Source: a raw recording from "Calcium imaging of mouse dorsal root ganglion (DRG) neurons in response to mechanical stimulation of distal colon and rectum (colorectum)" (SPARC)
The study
The authors keep thoracolumbar and lumbosacral DRGs connected to the mouse colorectum ex vivo, stimulate the colorectum mechanically and chemically, and record which sensory neurons respond and where they lie. This is one recording of many, not chosen for what it shows, so it may be uneventful.

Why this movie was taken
To record T12 DRG neurons (mouse 20200924, saline group) during graded distension of the colorectum (15 to 60 mmHg; stimulus read from the file name). VGLUT2 sensory neurons express GCaMP6f (brighter when calcium rises); widefield. Only a small share of a ganglion's neurons serve the colon. Left: fluorescence as deposited, reduced in size. Right: same field, aligned, showing each spot's rise over its baseline relative to its surroundings (black none, white 5%), lightly smoothed in space and time; it hides field-wide changes, and movement, focus shifts or debris can light it up. Rings or crescents there during tissue shifts are probably dust. There are 175 frames, one kept in 7 of 1225, so brief events can be missed. No time stamps (complete recordings of this series last about 30 to 35 s), stimulus onset times or scale are recorded.

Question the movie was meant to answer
Do any neurons in this ganglion change calcium during colorectal distension, and if so which, when and for how long?

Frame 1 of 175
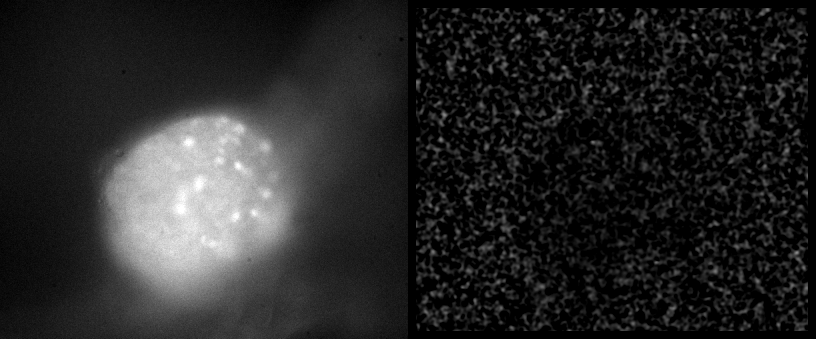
This T12 ganglion houses the cell bodies of sensory neurons, each with one axon that splits toward the periphery and the spinal cord. A small minority reach the colorectum, mainly through the splanchnic nerves. When the gut wall stretches, mechanosensitive channels in their endings depolarise the terminal, and spikes travel up the axon. Spikes that invade the soma open voltage-gated calcium channels, so GCaMP6f brightens; in other work GCaMP6f rises within tens to hundreds of milliseconds and decays more slowly, so sustained firing merges into a plateau. Graded distension from 15 to 60 mmHg should separate low-threshold stretch afferents from those needing stronger, potentially noxious pressure.

At this moment the ganglion appears to be at rest. It glows diffusely from many overlapping, out-of-focus VGLUT2 neurons, and a dozen or more somata stand out, mostly in the half facing the faint nerve-like band. Their brightness alone does not mean firing: it could reflect strong indicator expression, shallow position, or raised calcium in stressed cells. The change map shows no soma-sized rise above baseline, only speckle, which is weaker over the bright ganglion because its relative noise is lower. Any distension-sensitive neurons have yet to reveal themselves.

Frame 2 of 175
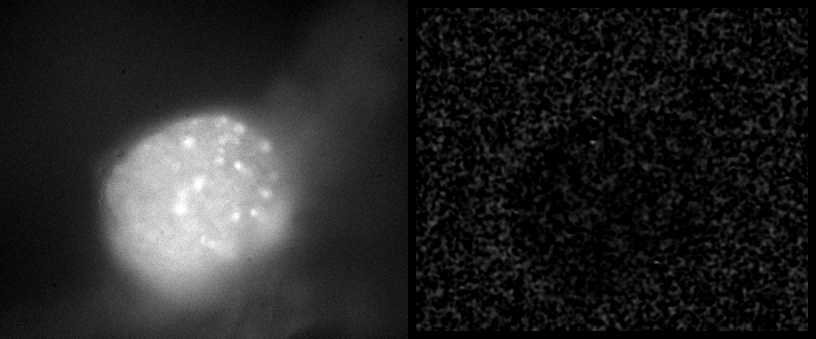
The ganglion still appears to be at rest, with no neuron showing a convincing calcium rise. The same somata stand out at about the same brightness. The change map gains only tiny flecks: one on the bright soma near the ganglion's upper edge, one just above it at the margin, and one over a dust speck near the opposite edge. The first two were already faintly present in the previous frame. A spike-driven rise should fill a soma as calcium enters through its membrane and spreads through the cytoplasm, but these flecks are much smaller than a cell. Because one sits on dust, which carries no indicator, a slight tissue shift is the likelier cause, although a weak start in the upper soma cannot yet be excluded. If that neuron is firing, its whole soma should brighten and stay bright over the next frames.

The quiet fits either a colon not yet distended or pressure still below the threshold of any colonic afferents here; the recording does not say which.

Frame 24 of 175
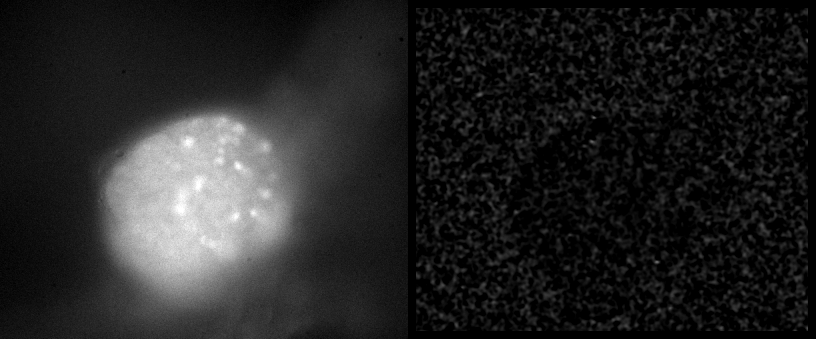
One neuron at the ganglion's margin, on the side facing the nerve-like band, probably fires early in the recording. A compact, soma-sized calcium signal appears there at frame 7, is strongest at frames 10 to 11, when it stands roughly 3% above its surroundings, and is gone by frame 14. If complete recordings last 30 to 35 s, that is about 1 s of raised calcium, as expected when one or a few spikes reach the soma and the calcium they admit is then cleared. In lumbosacral ganglia single spikes lift GCaMP6f by more than 3%, with recovery in 1 to 2 s [PMC6513768].

The whole ganglion shifts slightly in the same second, and a faint band along the upper margin follows its outline. The shift is too small to make this signal and recovers over several seconds, after the neuron has gone dark, so firing is the better reading. A tug from the gut or nerve could have caused both, but pressure is unknown. The fleck on the upper bright soma has neither spread nor strengthened into a cell-wide rise, so that neuron and the other bright somata remain quiet.

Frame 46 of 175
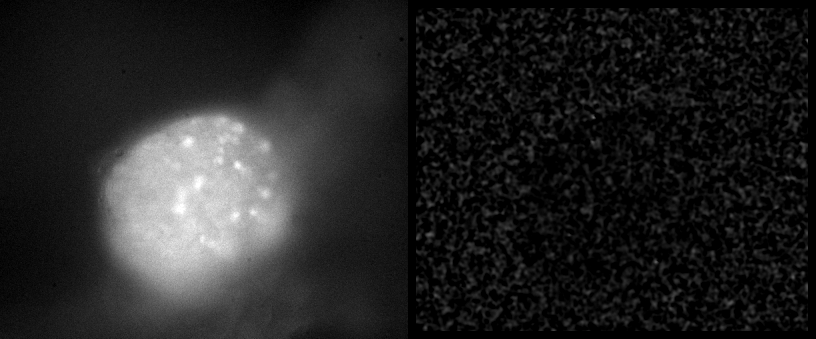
The marginal neuron facing the nerve-like band may fire once more, weakly, and the rest of the ganglion stays quiet through roughly the first quarter of the recording. At its earlier site a faint soma-sized signal rises at frames 35 to 36, about half as strong as the first one, and fades by frame 38, within about 0.6 s if the recording has the usual length. On its own this would be hard to separate from noise, but its return to the same spot, with no change in the neighbouring somata, makes a spike or two plausible.

The bright somata hold their intensity, and the flecks on the upper soma, the margin and the dust only wax and wane, which favours slight movement over firing. A brief dark rim along the upper margin late in the interval follows the ganglion's edge, so it probably reflects another small shift or focus change.

Silence elsewhere does not show that colonic afferents are absent or unstimulated. Few cells here may serve the colon, and out-of-focus glow dilutes a small GCaMP6f rise.

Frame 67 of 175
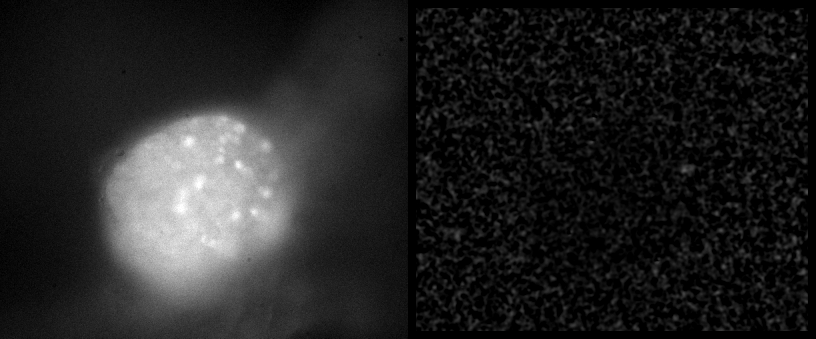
The marginal neuron facing the nerve-like band probably fires again. A compact patch about the size of a soma rises above the flicker only at the end of the interval, at its earlier site, at or very near a dim cell on that edge. It was not evident a few frames earlier, so it arose within roughly a second if the recording has the usual length. The patch is broad enough to be a cell body filling with calcium, as expected if spikes have reached the soma and opened its calcium channels.

The rise is small, nearly 3% over the neuron's surroundings, which is about what one spike gives in comparable ganglia [PMC6513768]. A slight shift at the ganglion's edge is a poorer explanation, because no matching rim appears along the margin and the same spot has lit before. The other somata, including the bright ones, remain quiet. The firing could be spontaneous, since the pressure at this moment is unknown.

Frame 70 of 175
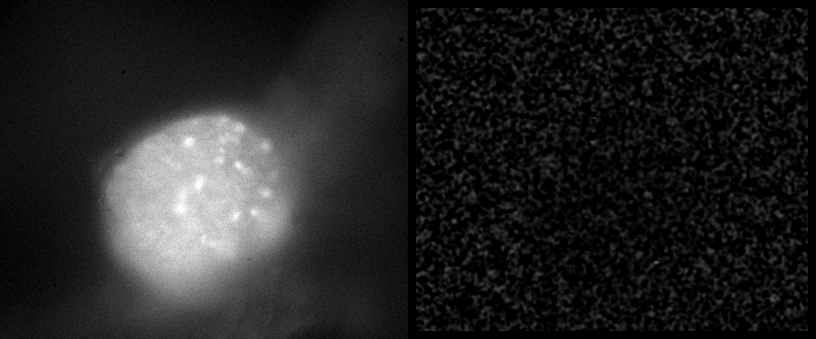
The marginal neuron's latest rise is brief: calcium is already leaving the soma. The patch is still present, weakly, one kept frame later, then sinks into the flicker. That is about 0.4 s or less if the recording has the usual length, and temporal smoothing may stretch it.

A loss this quick fits a spike or two, spontaneous or evoked, with calcium then pumped out or buffered. It doesn't rule out distension. In lumbosacral ganglia, colorectal afferents near threshold can fire only a few spikes during seconds of stimulation, and GCaMP6f begins to sum only above about 0.5 spikes per second [PMC6513768], so weak stretch drive could also appear as separate small transients. Strong, sustained firing should hold the signal up, and that is not seen. Noise could explain this one rise by itself, but it sits where the earlier signals were.

The other somata, including the bright ones, stay quiet.

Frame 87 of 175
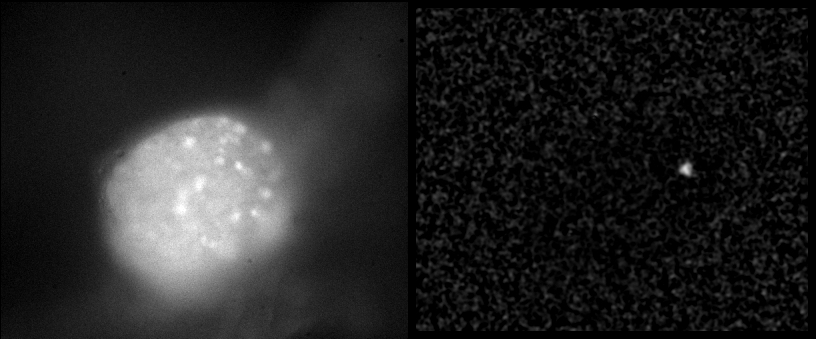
The marginal neuron facing the nerve-like band now fires more often and more strongly. Its soma-sized calcium signal rises at frames 72 to 73, strengthens at 76 to 77 and is gone by frame 80. It returns at frame 83 and climbs in two steps to frame 87, the largest so far, with the soma about 6% above its surroundings.

Each rise probably reflects one or a few spikes that let calcium into the soma faster than it is cleared, with GCaMP6f falling back once they stop. If the recording has the usual length, peaks now come about 1 to 2 s apart, closer than earlier in the recording. The last climb starts before the signal has been down for long, so more spikes may be arriving. Movement is an unlikely cause: the ganglion shifts slightly around frame 77, but a shift of that size barely alters this spot, and the neighbouring somata don't change with it.

Growing pressure could recruit a colonic afferent this way, but spontaneous firing fits too. The other neurons stay quiet.

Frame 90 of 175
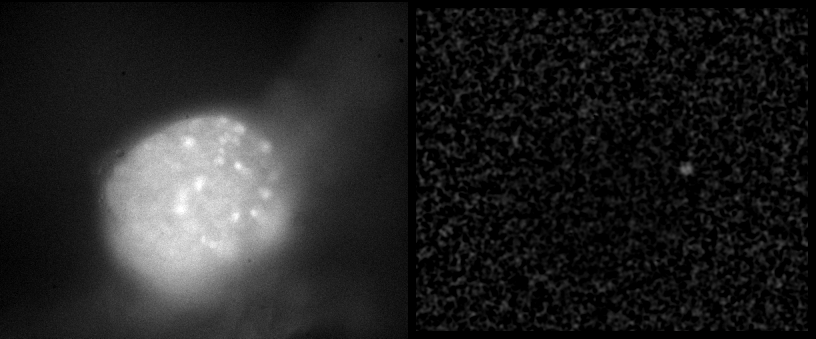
The marginal neuron's burst appears to be ending, with calcium now leaving its cytoplasm faster than new spikes bring it in. Its signal stays strong one kept frame past the peak, then steps down to roughly half by frame 90 without moving or spreading. If the recording has the usual length, that takes about 0.5 to 0.6 s. Pumps, mitochondria and buffers probably clear the calcium, while GCaMP6f's own unbinding adds lag. A smooth fall in one soma-sized spot fits a calcium transient better than a tissue shift, and strengthens the case for firing, although temporal smoothing rounds its time course.

The decline means that spikes have stopped or slowed, but some calcium elevation remains. An afferent firing briskly under steady pressure would be expected to hold a plateau, so this looks like sparse or intermittent spiking. A weakly driven stretch afferent, a rapidly adapting one and a spontaneously active cell could all do that. No neighbour joins in.

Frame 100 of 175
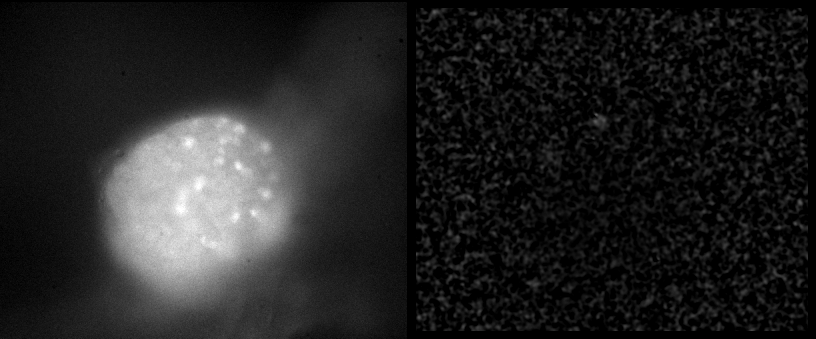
The marginal neuron facing the nerve-like band has returned to rest, and a second neuron is starting to fire. The first cell's remaining calcium signal is lost in the flicker by about frame 93 and stays absent. Spikes have probably stopped long enough for pumps and buffers to restore its resting calcium. The absence of a plateau speaks against brisk, sustained firing, though not against weak stretch drive.

A weak, soma-sized rise emerges at the ganglion's upper margin, just beyond the bright upper soma. It is absent at frame 97, first hinted at 98 and clearer at 99 and 100, as expected if spikes are letting calcium into a dim cell body. It is broader than the flecks there, which sit on or beside dust. A shift could mimic it, but neighbouring stretches of the same margin do not change with it. The two cells become active one after another, which rising pressure or unrelated spontaneous firing could produce.

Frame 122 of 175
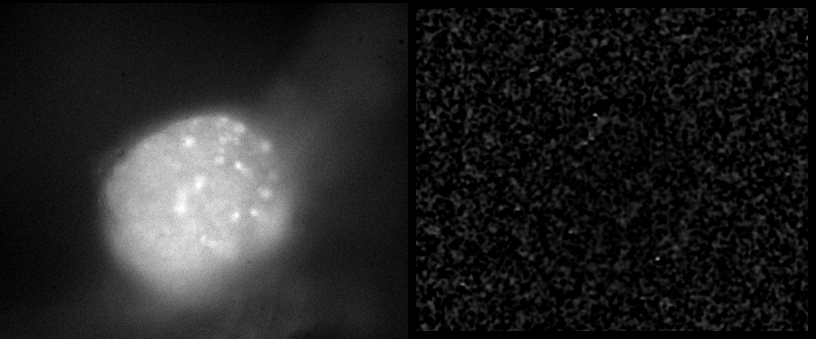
The second neuron, at the upper margin, now probably did fire, and for longer than the first. Its soma-sized calcium signal strengthens through frame 104, is highest near frame 107, then lingers at a lower level until about frame 119 and is almost gone by frame 122. Counted from its first hint at frame 98, that is roughly 3.5 to 4 s if the recording has the usual length. Spikes probably brought in calcium fastest early on, then slowed enough for clearance to catch up; continued sparse spikes could explain the tail.

The sharp flecks beside it and on dust persist or grow as the broad signal fades, so they probably reflect a slight shift. The neighbouring margin stays level while this cell peaks, so a shift hardly explains its signal.

The first neuron stays quiet, so the two acted in turn. Afferents with different thresholds or adaptation could do this, but so could independent spontaneous firing. A fainter soma-sized flicker in the interior at frames 118 to 122 is too weak to call.

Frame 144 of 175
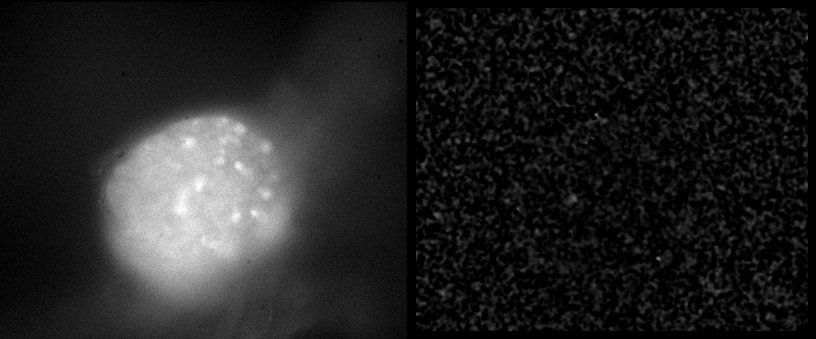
A third neuron probably starts firing, this one in the ganglion's interior beside the bright central somata, on the side away from the nerve-like band. Its soma-sized calcium signal builds gradually from about frame 131, is clear by frame 135, strongest near 138 and only slightly weaker at 144, lasting at least about 2.3 s if the recording has the usual length. A climb this slow suggests several spikes adding up, since calcium from a single spike should rise at once and then decay. Movement is a poor explanation here, because the spot lies away from the edge and its brighter neighbours do not change with it.

The second neuron at the upper margin rises again at frames 126 to 128 and 135 to 139, with a lull between, which fits two further short bursts. A faint rim along the margin by frame 140 shows some tissue shift, but both rises are compact, reach the same soma-sized spot as before, and are not shared by the neighbouring margin. The first neuron stays quiet. Scattered activation could reflect recruitment by pressure or spontaneous firing.

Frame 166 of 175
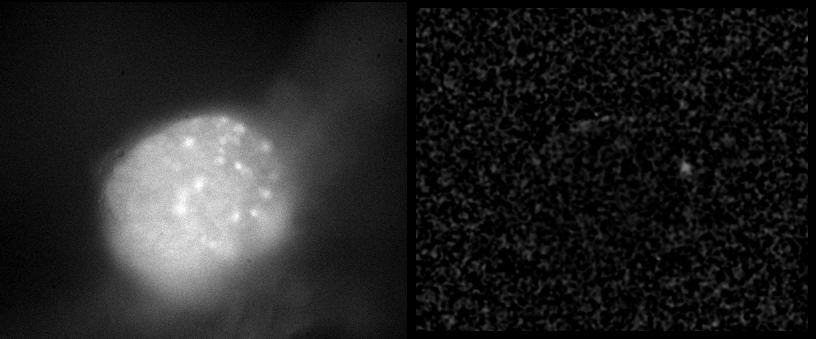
The first neuron, on the margin facing the nerve-like band, probably fires again. A soma-sized calcium signal appears at its earlier site, absent at frame 162, faint from 163 and clear at 166, so it rose in two steps within about 0.8 s if the recording has the usual length. Fresh spikes have probably opened the soma's calcium channels after some 12 to 14 s without a clear signal, although a much fainter rise near frame 156 may have come first. Its return at the same spot, while the nearby bright somata hold steady, makes this cell the best-supported active neuron here. Whether renewed stretch or intrinsic firing drives it remains unknown.

The third neuron, in the interior, goes back to rest: its signal stays weakly raised until about frame 152 and is nearly lost by 155, so it was active for about 4 s in all.

Along the upper margin, a faint rim comes and goes, following the ganglion's outline rather than a soma. It points to repeated slight shifts, and the second neuron shows no further clear burst.

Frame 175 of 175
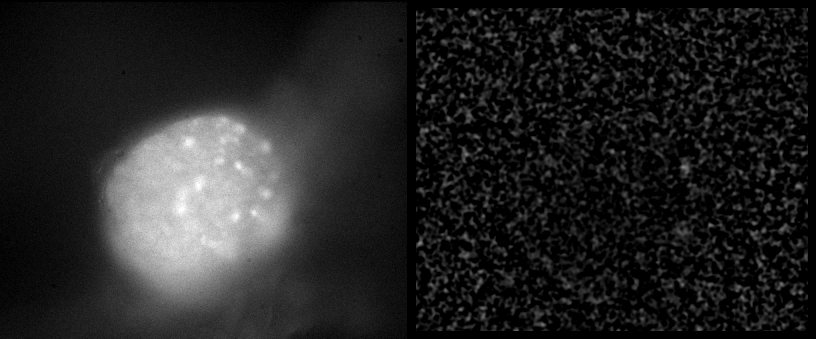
The first neuron, on the margin facing the nerve-like band, probably ends one brief burst and begins another. Its calcium signal holds through frame 167, falls through 168 and 169 and is lost by 171, then returns at the same spot at frames 173 to 175, about 1 s after the fall if the recording has the usual length. Repetition fits spikes arriving singly or in short volleys, separated by clearance. The upper-margin rim fades alongside the fall, but the shift it marks is far too small to change this spot by the 3 to 4% seen, so firing remains the better explanation. The recording stops before this last rise can be followed down. A fainter patch farther along that side at the end is too weak to call, especially as noise rises in the last frame.

Overall, the first neuron probably fired repeatedly, the one at the upper margin for several seconds with two shorter returns, and an interior one once. None held a steady plateau, and without pressure timing these events can't be assigned to distension.

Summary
VGLUT2 sensory neurons carry colonic stretch to the spinal cord. When spikes invade a soma, calcium enters through voltage-gated channels and GCaMP6f brightens until pumps and buffers clear it. In this T12 ganglion nearly every visible neuron stayed quiet, but three probably fired. Times assume a 30 to 35 s recording.

- First neuron, margin facing the nerve-like band: it fired briefly and repeatedly. Its signal rose at frames 7–12 (about 1 to 2.5 s), faintly at 35–36, then at 67–68, 72–73 and 76–77, and most strongly at 83–91 (about 14–18 s). After a pause it returned at 163–168 and 173–175.
- Second neuron, upper margin: it was active at frames 98–119 (about 17–24 s), peaking at 107, with shorter returns at 126–128 and 135–139.
- Third neuron, interior: it was active from about frame 131 to 153 (about 22–31 s).

Slight tissue shifts occurred, but neighbouring tissue did not show these rises. No neuron held a steady plateau, although the second and third stayed raised for about 4 s.

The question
The movie answers this partly. Three neurons probably changed calcium: the marginal cell in transients of about 0.4 to 1.7 s, the upper-margin cell for about 3.5 to 4 s plus two short returns, and the interior cell for about 4 s. At their peaks the first two stood about 6% and 4% above their surroundings and the third about 2.5%. Frame 87 is the best single piece of evidence. The movie can't show that distension caused any of this, because pressure timing is missing. In an L6 recording of this series, probably also distension, one neuron repeats four plateaus of roughly 3 to 6 s, as four pressure steps would predict; no cell here does. A second distension recording from this ganglion shows no comparably strong signal at these three sites and a different cell active for about 4 s. Silence elsewhere doesn't exclude weak, deep or unlabelled afferents, or slow changes shared across the field.

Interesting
1. The marginal neuron signalled in short, irregular transients that crowded together before its largest one, about 1 to 2 s apart. In lumbosacral ganglia one spike lifts GCaMP6f by more than 3%, and colorectal afferents near threshold may fire only a few spikes in seconds [PMC6513768]. These could therefore be single spikes or small volleys, driven by weak stretch, colonic contractions or intrinsic firing. I am confident of the main events, less so of the one at 35–36. Synchronised pressure and contraction records, repeated distensions, and cutting the splanchnic nerve would separate these.

2. The brightest somata showed no response while activity arose at dimmer sites. Bright cells may serve other organs, express more indicator, or hold high resting calcium from stress. The two brightest are partly saturated in the displayed fluorescence, so the silence of those two is less secure. Depolarising with potassium would show which cells can still respond, and retrograde tracer from the colon would show which serve it.

3. The three neurons acted largely in turn, and each signal stayed within one soma. Different thresholds, later recruitment at higher pressure, or chance could explain the order. Colonic inflammation in mice strengthens gap-junction coupling between satellite glia and makes colonic neurons hyperexcitable [PMC4602093]; this saline-group ganglion shows no sign of coupled firing, but three cells are too few to judge. Comparing inflamed ganglia with and without gap-junction blockers would test this.

